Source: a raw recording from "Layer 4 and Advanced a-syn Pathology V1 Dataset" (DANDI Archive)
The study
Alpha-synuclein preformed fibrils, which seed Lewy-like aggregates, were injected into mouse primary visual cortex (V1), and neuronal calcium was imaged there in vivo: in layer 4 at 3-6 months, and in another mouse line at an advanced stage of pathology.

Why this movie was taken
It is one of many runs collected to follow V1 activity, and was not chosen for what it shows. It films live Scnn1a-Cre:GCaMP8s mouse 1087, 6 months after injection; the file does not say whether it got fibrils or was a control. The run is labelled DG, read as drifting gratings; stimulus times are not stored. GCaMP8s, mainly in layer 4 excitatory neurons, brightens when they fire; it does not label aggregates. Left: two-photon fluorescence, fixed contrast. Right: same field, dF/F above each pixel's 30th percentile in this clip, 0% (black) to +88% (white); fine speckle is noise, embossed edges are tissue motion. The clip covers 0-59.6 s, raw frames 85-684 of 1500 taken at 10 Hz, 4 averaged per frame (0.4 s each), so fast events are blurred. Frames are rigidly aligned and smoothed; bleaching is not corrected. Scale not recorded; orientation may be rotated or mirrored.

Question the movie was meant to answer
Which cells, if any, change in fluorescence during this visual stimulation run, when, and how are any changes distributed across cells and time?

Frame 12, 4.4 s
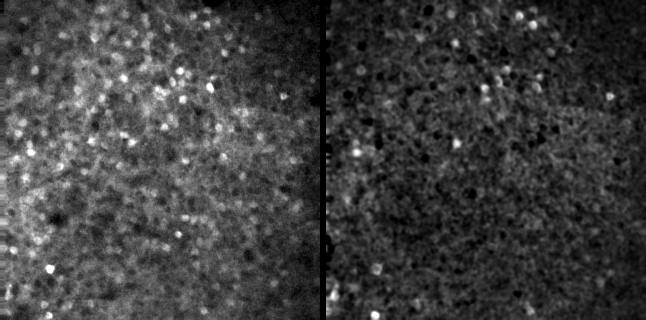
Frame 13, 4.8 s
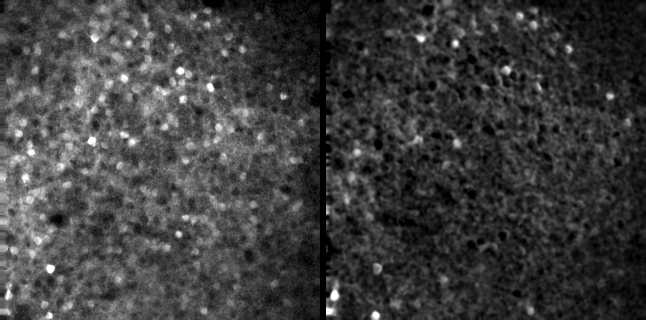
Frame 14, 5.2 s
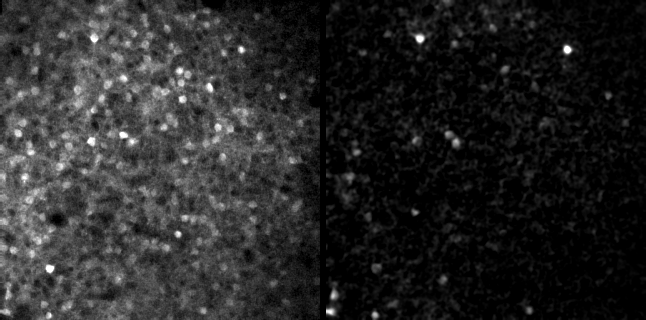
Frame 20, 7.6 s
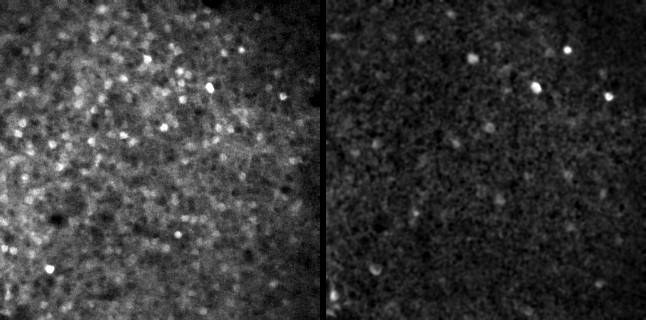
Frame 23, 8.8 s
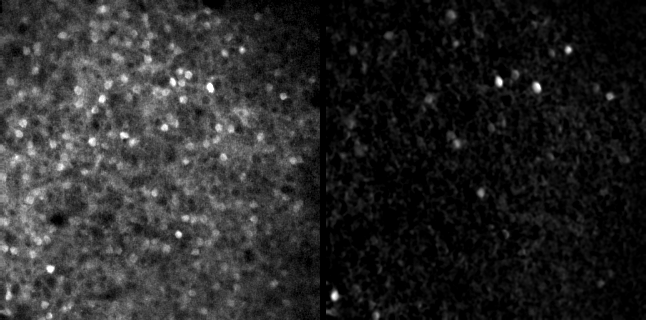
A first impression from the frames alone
One neuron keeps a beat of about 4 s for nearly the whole minute. It rises repeatedly near 4.4, 8.4, 12.8, 20.0, 24.8, 28.4, 32.4, 36.4, 40.0, 48.8, 52.0 and 56.8 s, with weak cycles near 16.8 and 44.8 s, while most cells fire irregularly. The constant phase over so many cycles argues for an external clock, probably the grating cycle, over intrinsic bursting, which would drift. A cell answering nearly every cycle would be broadly tuned, or driven by stimulus onset or luminance rather than by direction. It gives a candidate internal marker of the missing stimulus times.

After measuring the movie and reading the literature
Visual cortex neuron follows a four-second stimulus clock
One neuron in the mouse visual cortex brightens on 14 of 14 turns of a 4-second cycle, and because a minority of cells in all five visual-stimulation recordings, but none in the one spontaneous recording, share that beat, it is most likely following the picture on the screen.

A layer 4 neuron should fire when its preferred pattern appears, so a cell that fires on nearly every trial reveals when trials occur. The first reader saw such a cell near the lower edge and guessed that its beat was the missing stimulus clock. No stimulus log is stored and the other 90 s were not available, so the link to the stimulus is an inference, though a strong one.

The cell is real. A peak finder given no period finds 14 peaks, one in each of 14 four-second cycles and none between; a stricter score credits 12 of 14. Peak-to-peak intervals vary from 3.2 to 4.8 s, yet the error does not accumulate: mean period 4.007 +/- 0.010 s. That separates a clock from a burster. Image motion does not follow the cell; the ring around it carries a weaker 4 s signal.

The contrast with irregular neighbours needs amending. Forty-three of 278 cells share the period, about three expected by chance; 235 do not.

The decisive evidence is in the other movies. All four other stimulation runs, three of them from other mice, peak at 3.99-4.01 s (37, 64, 41 and 33 locked cells). The one spontaneous run has none of 221. That control is imperfect: it is two months earlier, in another field, and has rhythms of its own at 0.42 Hz (25 cells, one shared phase, probably motion) and 0.30 Hz (13 cells, unexplained). In the stimulation runs, cell phases in the first half minute predict those in the second (0.41-0.62, against 0.07 in the spontaneous run).

Several measurements are less friendly. Two of the other stimulation runs have some 4 s motion, and whole-field brightness carries the period in several runs, so a small light leak is not excluded everywhere. Varied phases between cells argue against it in the main movie. Whether stimulus and acquisition start together is unproven: four runs agree (p about 0.07), a fifth has no common phase.

Frame averaging and alignment have no 4 s period, and the spontaneous run was processed the same way. The minute-long excerpt favours a 4 s Fourier peak, but the gridless test agrees.

Broad tuning, onset drive and luminance drive cannot be separated, since no direction order could be recovered. Injection status is unknown, so nothing can be said about synuclein. Published work makes the biology ordinary: most mouse layer 4 cells respond to gratings, with broad tuning (PMC7092962). What is left as new is modest: these unlabelled runs reveal their own 4 s cycle.

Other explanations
1. Intrinsic bursting or network rhythm: about 2%. Against: the same period in 5 of 5 stimulation runs from four mice and 0/221 locked ROIs in the spontaneous run. For: only one spontaneous run, two months earlier in another field, which has narrow rhythms of its own (0.42 Hz in 25/221 ROIs with common phase R = 0.96 and a motion ratio of 6.4, so probably motion or a global signal; 0.30 Hz in 13/221 with no motion peak, unexplained).
2. Motion or focus: about 1%. In the main movie motion has little 4 s power (ratios 0.5-3.0) and does not follow the cell. Axial motion was not measured. In two other movies one motion axis has a modest 4 s ratio (3.9, 4.1), so some locked ROIs there could be motion.
3. Monitor light leak or other acquisition periodicity: about 2%. Against: varied phases between cells and amplitudes that differ between cells on the same trial. For: ring and whole-field brightness carry a 4 s component in several runs; neuropil response is the likelier reason, but a small leak is not excluded.
4. A sharply tuned cell firing by chance between preferred trials: unlikely, as the weak cycles also peak in phase.
5. Pathology-related cell: untestable; injection status and aggregates are unknown.

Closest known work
Nearest: PMC7092962 (opened by passages), O'Herron et al. 2020, mouse V1 drifting gratings by depth. Same: about 90% of layer 4 cells respond; tuning is broader than in superficial layer 2/3 (bandwidth 42.6 vs 32.4 degrees) and the weakest visually evoked response is larger (24% vs 18% of peak), so a cell answering most trials is unsurprising. Differs: 6.5 s gratings with 13 s blanks, no synuclein. It also differs in count: 15-28% of ROIs lock here against about 90% responsive there, but a periodicity test misses sharply tuned cells, so the figures are not comparable.
PMC6971207 (opened by passages): layer 4 Scnn1a-Cre neurons, gratings 3 s on and 5 s grey; one-photon endoscope, no synuclein.
PMC8643497 (opened by passages): two-photon after fibril seeding, but somatosensory layer 2/3 and whisking.
PMC11785254 (opened by passages): cortical hyperexcitability after fibrils; the keyword passages showed no grating experiment.
Left as new: only the 4 s period of these unlabelled runs and this one cell.

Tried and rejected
Repeating direction sequence: weak peaks at lags 11-12 on raw cycle means vanished with response amplitudes. 8 s alternation: folding at 20 frames explains 53% against 51% at 10, no real gain. Same cell in other runs of this mouse: no match. Motion and neuropil as cause.
Processing of the movie: averaging 4 raw frames, rigid alignment and smoothing have no 4 s period (10 displayed, 40 raw frames), and the spontaneous run, processed alike, lacks it. The excerpt is 60 s, exactly 15 cycles, which puts 4 s on an FFT bin and favours its detection; the gridless test still gives 3.99-4.01 s. The dF/F baseline could distort small amplitudes, so timing was taken from fluorescence. Averaging limits timing to 0.4 s. A check failed on an import and a check stopped before its plots; both were redone.

